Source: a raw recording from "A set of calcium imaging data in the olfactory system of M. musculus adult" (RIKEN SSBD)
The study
Two-photon GCaMP imaging in living adult mice of sensory neuron cell bodies, their axon terminals in olfactory bulb glomeruli, and mitral/tufted (M/T) cells, comparing activity during nasal airflow and during odors at several dilutions.

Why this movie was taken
It is one of many odor trials, not chosen for what it shows. The mouse is tracheotomized, with artificial sniffing (one cycle per 0.6 s, inferred). GCaMP3 (brighter when calcium rises) is in olfactory bulb M/T cells, probably dendrites in glomeruli (inferred). Odor: valeraldehyde 1:100 (inferred from the file label) for 12 s; onset at about 55 s, so end near 67 s, is inferred, not recorded. Both panels show the same 509 x 24 µm strip, 0.66 µm per pixel. Top: fluorescence in gray. Bottom: dF/F against the mean of 48-53 s, 4 µm blur: black no change, red +30%, yellow +80%, white +150% or more, blue -25%, cyan -50%. 264 frames, 0.106 s apart, each the mean of 3 scans, cover 48.0-75.9 s of an 81 s recording. No motion or bleaching correction, so movement can mimic signal changes; detector offset is not subtracted. No breathing trace.

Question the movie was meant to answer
Does M/T calcium change around the odor period, and if so where, when and in which direction, and does it follow the sniff cycle?

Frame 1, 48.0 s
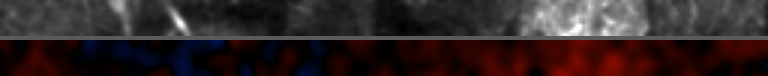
Mitral and tufted cells, the output neurons of the olfactory bulb, each send a primary dendrite into a glomerulus, where its tuft receives glutamate from sensory axons that mostly share one odorant receptor. Spikes and synaptic input raise dendritic calcium, which GCaMP3 reports, smoothed over a few hundred milliseconds. Periglomerular and short-axon cells can suppress these tufts, so an odor may raise or lower calcium. Sensory neurons also respond to airflow itself in other work, so artificial sniffing alone could drive a rhythm. Valeraldehyde, an aliphatic aldehyde, will test which tufts it recruits or silences on top of that.

The bright, mottled patch about 85 µm across is probably one glomerulus packed with labelled tufts. The two bright processes far from it probably belong to single M/T cells; one tapers like a cell body running into a dendrite. Dimmer neuropil surrounds them. About 7 s before the expected odor onset, the bright glomerulus already sits about 10% above its own baseline average, while the processes are a few percent below theirs. The tufts are therefore probably fluctuating without odor, perhaps caught in an active sniff phase. A single frame cannot show sniff locking, and slight tissue movement or slow bleaching could give similar differences. High resting brightness may reflect dense expression as much as high calcium.

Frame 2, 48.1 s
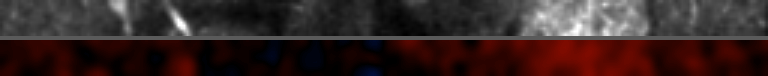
The glomerular tufts hold their modestly raised calcium, with no clear new response. The elevation, now about 13% above the baseline mean, looks more even because the flank nearer the thin processes has risen towards the level of the rest. If that is real, tufts across the glomerulus are probably sharing one excitatory drive, as expected when they receive the same sensory axons and are coupled to one another, as known from other work. But 0.1 s is only about a sixth of a sniff cycle, and one step this small could be noise.

The two thin processes change more, going from a few percent below their averages to about 5% and 9% above. They stay in place as they brighten, so the earlier dip need not be inhibition: their calcium may be climbing slightly later than the glomerulus does. Sniff locking needs several cycles to judge.

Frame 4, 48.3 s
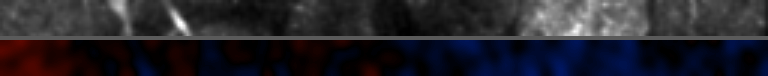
The tufts in the bright glomerulus lose their raised calcium within about 0.2 s, passing through the baseline average to about 5% below it. The decline runs through two successive samples and covers the whole glomerulus, so it probably marks the end of a shared excitatory drive, as calcium is cleared and GCaMP3 releases it. Going below the average need not mean inhibition, because that average includes any peaks and troughs of an ongoing rhythm.

Neuropil beyond the thin processes, at the far end of the strip, is still rising, to about 7%, as the glomerulus falls, which argues against a uniform loss of excitation light or detection. It may belong to another glomerulus that follows the same sniff slightly later. The tufts keep their outlines, but dim neuropil flanking the glomerulus falls too, so shared out-of-focus signal or a focus shift remains possible. Sniff locking would require this to recur about every 0.6 s.

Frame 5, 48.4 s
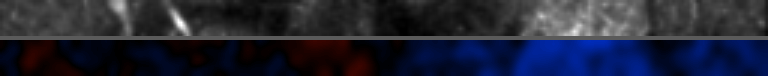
The tufts of the bright glomerulus keep losing calcium, deepening from about 5% to about 13% below their average. The fall is now some 26 points of dF/F in 0.3 s, half a sniff cycle, so it is larger than frame-to-frame flicker and fits a shared drive withdrawing between inhalations. GCaMP3 can follow a fall this quick: its calcium release has a half-time near 0.46 s at 20 °C and, by the fold-difference reported, roughly 0.13 s at body temperature (PMC4630588). Local inhibition may help, but the movie cannot show it. The dark gap and neighbouring tufts at the glomerular edge stay in register, which argues against sideways movement, though not a focus shift.

The far-end neuropil has mostly returned to baseline, while dim neuropil between the thin processes and the glomerulus is slightly raised, by about 3%. The far-end rise was therefore brief, and the idea of a glomerulus following the sniff with a delay remains weakly supported. A rebound within about 0.3 s would favour sniff locking.

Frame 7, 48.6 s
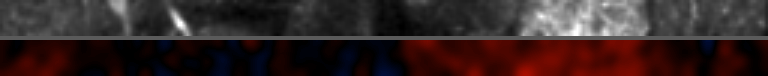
The glomerular tufts regain calcium quickly, rising from about 13% below their average through baseline to about 12% above it within 0.2 s. This is the rebound that sniff locking predicted: the glomerulus is back at its opening level about 0.6 s later, one inferred cycle. The next puff of nasal air is probably driving the sensory axons, and the tufts with them, before any odor is expected. One cycle is still thin evidence.

Dim neuropil beside the glomerulus, on the side of the thin processes, rises in step as far as the dark gap, by about 14 points against the glomerulus's 25. Beyond the gap, the thin processes have barely begun to rise and the far-end neuropil gains only a few percent, so the rhythm differs between structures and is not a global change in light. The neighbour may share airflow drive or catch out-of-focus signal. Rise and fall are both within reach of GCaMP3 at body temperature and the tufts do not shift sideways with them, although a small rhythmic focus movement from breathing or pulse is not excluded.

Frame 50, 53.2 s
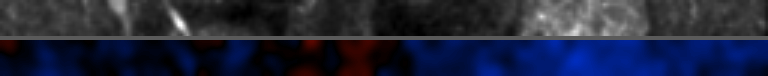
Before any odor is expected, airflow is probably already pacing M/T calcium across much of the strip, with no lasting change. The bright glomerulus repeats its swing every 0.60 s; in the latest cycle it climbs from about 14% below baseline to 10% above within 0.2 s, then falls back to about 13% below over the next 0.3 s. About eight such cycles have now run, so entrainment by the artificial sniff is well supported.

The two thin processes take part too, swinging by about ±8% and ±4%, and they peak about 0.1 s after the glomerulus. The far-end neuropil also follows weakly and late: its rise recurred at 48.7 s, and small ripples continue. A shared change in light would move everything at once, so these delays favour separate neural drive, such as later-firing cells. Dim neuropil on the near side of the glomerulus follows in phase at about half the size, through shared drive or out-of-focus signal. The tissue barely shifts in plane with the rhythm, which leaves only a small focus movement as a mechanical alternative. A dim patch beyond the dark gap is about 3% up at this trough, too little to interpret from one cycle.

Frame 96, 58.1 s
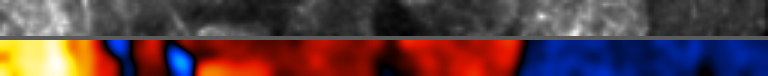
Valeraldehyde has probably begun to act, recruiting some M/T tufts and lowering calcium in others. From 55.1 s the far-end tufts, dim before, climb to about 100% above baseline within one sniff, step higher with the next, and then hold about 110-130%, stopping sharply at a mottled patch's edge. This is probably a second glomerulus whose receptor binds the odor. A smaller dome-shaped patch beside the thin processes starts with it, peaks near 80%, and now swings between about 35% and 65% with each sniff, so a rhythm rides on the sustained response. Neuropil between the glomeruli gains 20-35% and ends abruptly at the bright glomerulus's border, so at least the part beside it is probably a separate group of tufts.

The bright glomerulus goes the other way: its first odor sniff brings a peak of only about 2% instead of 10%, and over three or four sniffs the cycle sinks to between 8% and 23% below baseline. Lateral inhibition through periglomerular or short-axon cells is plausible, but in other work suppressed M/T calcium was nearly always matched by reduced glutamate input (PMC8059884), so weaker sensory drive is an equal candidate.

The thin processes first brighten slightly, then fade from about 55.6-56 s to 20-30% below baseline by 58 s, losing most of their sniff ripple. They stay in place and do not broaden as blur would make them, so falling calcium in these cells is more likely than defocus.

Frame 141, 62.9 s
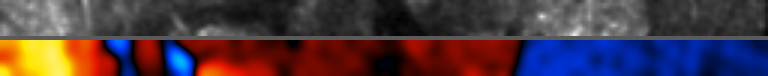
About 8 s into the expected valeraldehyde period, the same tufts remain recruited and the same ones suppressed, while the recruited tufts slowly adapt. The far-end glomerulus has slipped from peaks near 130% to 106%, now sagging to 80% between sniffs, and the dome-shaped patch swings between about 33% and 57%. Fading receptor current, growing inhibition or bleaching could each contribute. Over some eight cycles the far-end signal peaks about 0.15 s after the bright glomerulus, too consistently to be sampling error, which could mean later drive or slower calcium clearance.

The bright glomerulus keeps its rhythm below baseline, between about 8% and 26% below. Its swing is about two-thirds of the pre-odor one and its peaks come some 0.1 s earlier in the sniff cycle than before odor. That change of timing fits a drive cut short within each sniff, by inhibition or by altered sensory input, better than a simple loss of brightness.

The thin processes stay about 25-35% down, and their former ripple has shrunk to about 1-2%. Losing both their resting signal and their sniff rhythm fits cells that have largely stopped firing.

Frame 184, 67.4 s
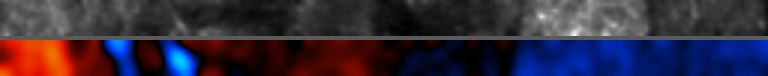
Valeraldehyde is probably clearing from the nasal air, and the tufts it had recruited are losing calcium while airflow still drives the bright glomerulus. The far-end glomerulus had adapted further, to peaks of 75-90%; after its last peak at 66.8 s it falls within 0.6 s to about 35%, and the dome-shaped patch goes from about 53% to near baseline. Neither rebounds when the bright glomerulus next rises, as expected if the latest sniff carried little odor. The smooth decline probably combines fading receptor drive with calcium clearance and GCaMP3 unbinding.

The bright glomerulus climbs from about 25% below baseline to baseline within 0.2 s, against odor-period peaks 4-10% below, then falls to about 13% below. Suppression may be starting to lift in the very sniff that loses the odor, which makes bleaching or a slow focus shift a poor explanation for its low mean, though one cycle cannot establish recovery.

The thin processes are still at their lowest, 30-40% down. They outlast the odor response of the other tufts, as slow recovery from inhibition could produce; a local change of focus would have to ignore the neighbouring structures, which keep their outlines.

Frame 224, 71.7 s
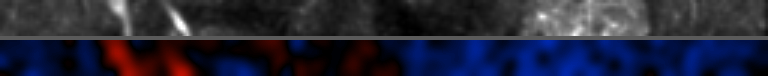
The tufts that valeraldehyde recruited have lost their response, while airflow still drives the bright glomerulus, consistent with odor having cleared. The far-end glomerulus decayed smoothly to baseline by about 68.5 s and now stays about 5% below it through a full sniff; the dome-shaped patch sits about 7% below. This undershoot may be lingering inhibition or bleaching.

The bright glomerulus now swings from about 20% below baseline to 2% above, recovering nearly all of its pre-odor range, and its peaks return to about their pre-odor time in the sniff. Suppression has therefore probably lifted, leaving the mean slightly low. The dim patch between dome and dark gap is only a few percent up at its trough.

The thin processes recover last and in steps. One climbs from about 34% below baseline at 68.2 s to peaks of roughly -14%, -2%, +10% and +14% in successive sniffs, sagging in between; the other follows the same course a little more slowly. Calcium added one sniff at a time is what returning airflow-driven firing should produce, and it is hard to explain by tissue sliding back into focus. Both now sit 10-20% above baseline at their peaks, which may be a rebound after inhibition.

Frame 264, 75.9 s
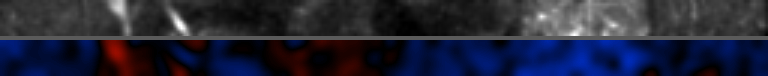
The M/T tufts have settled back into their airflow-driven state some 9 s after the inferred odor end, with no late valeraldehyde response. The bright glomerulus climbs from about 17% below baseline to 3% above within 0.2 s, then falls again, one swing per inferred 0.6 s sniff. The swing is nearly its pre-odor size around a mean about 7% lower, so slow bleaching or residual inhibition may remain.

The far-end glomerulus and the dome-shaped patch stay about 5-8% below baseline with little rhythm, so their strong response needed more than airflow. A dim patch between dome and dark gap again rises about 3% near the bright glomerulus's trough and sags at its peak; a glomerulus on another sniff phase is possible, but the change is barely above noise.

The thin processes have their sniff ripple back, about ±7% and ±4%. One stays raised throughout, while the other gains on one flank and loses on the other, the mark of displacement. The tissue has slid slowly across the width of the strip by about 1 µm since the start, enough for that flank pattern. It is now further displaced than when the processes were dim, yet they are bright, so drift in the plane does not explain their fading.

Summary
M/T cells receive sensory-axon glutamate in glomerular tufts, while local interneurons can suppress them; GCaMP3 reports the resulting calcium. From 48.0 s, before odor, the bright glomerulus swung between roughly 12% above and 13% below baseline every 0.60 s, probably driven by airflow. The thin processes swung too, about 0.1 s later.

At 55.1 s calcium in the far-end glomerulus rose abruptly, stepped higher one sniff later, and peaked near 130% at 56.6 s. A dome-shaped patch reached nearly 80%. Both lasted through the odor, declining by about a third or more, while the bright glomerulus kept cycling around a lower mean, 5-26% below baseline. The thin processes faded from about 56 s and lost their ripple.

The far-end response collapsed between 66.8 and 68 s, then undershot slightly. The bright glomerulus regained baseline peaks in the first sniff after 67 s and nearly its full swing by 71.7 s. The thin processes returned later, from 68.3 to 71 s, in sniff-by-sniff steps.

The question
The movie answers yes, in both directions. Calcium rose in the far-end glomerulus, the dome-shaped patch and, more weakly, the neuropil between them (55.1-67 s), and fell at the end. It fell in the bright glomerulus and, more deeply, in the thin processes, and recovered. A focus shift is an unlikely cause: the bright glomerulus has nearly the same fine texture late in odor and after recovery, and in-plane drift was slow, about 1 µm, and did not reverse. Three repeats of the trial show the same main pattern in the glomeruli. The cause of suppression is not shown: lateral inhibition is plausible, but in other work reduced glutamate input accompanied nearly all M/T suppression (PMC8059884).

Calcium followed a 0.6 s rhythm before, during and after odor, and the odor-driven signals rode on it. Without a breathing trace, its link to the sniff remains inferred. No blank or second odor was compared, so odor specificity is not established, and the uncorrected detector offset makes percentages approximate.

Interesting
1. During odor, the bright glomerulus peaked about 0.1 s earlier in the sniff cycle, and moved back afterwards; all four trials agree. Odor may shift when airflow-driven tufts are active, or inhibition may cut each peak short; odor-driven light from neighbours could also pull the timing. The shift is clear, its cause uncertain. Faster imaging against a recorded airflow trace would test it.

2. As the far-end glomerulus adapted, its mean fell from about 120% to 75% but its sniff swing stayed near ±10%. Adaptation may remove a steady component while each sniff still adds a similar amount; partial indicator saturation early on could do the same. Imaging the sensory axons in the same glomerulus at several dilutions would separate these.

3. The thin processes are probably parts of single M/T cells silenced by the odor. They faded in place without broadening, lost their sniff rhythm, and recovered in sniff-sized steps. In one repeat, one of them faded while its neighbour stayed bright, which a shared displacement would not produce. Confidence is moderate to good that their calcium fell. A calcium-insensitive red marker would confirm it; blocking GABA receptors, alongside glutamate imaging, would test inhibition against lost drive.

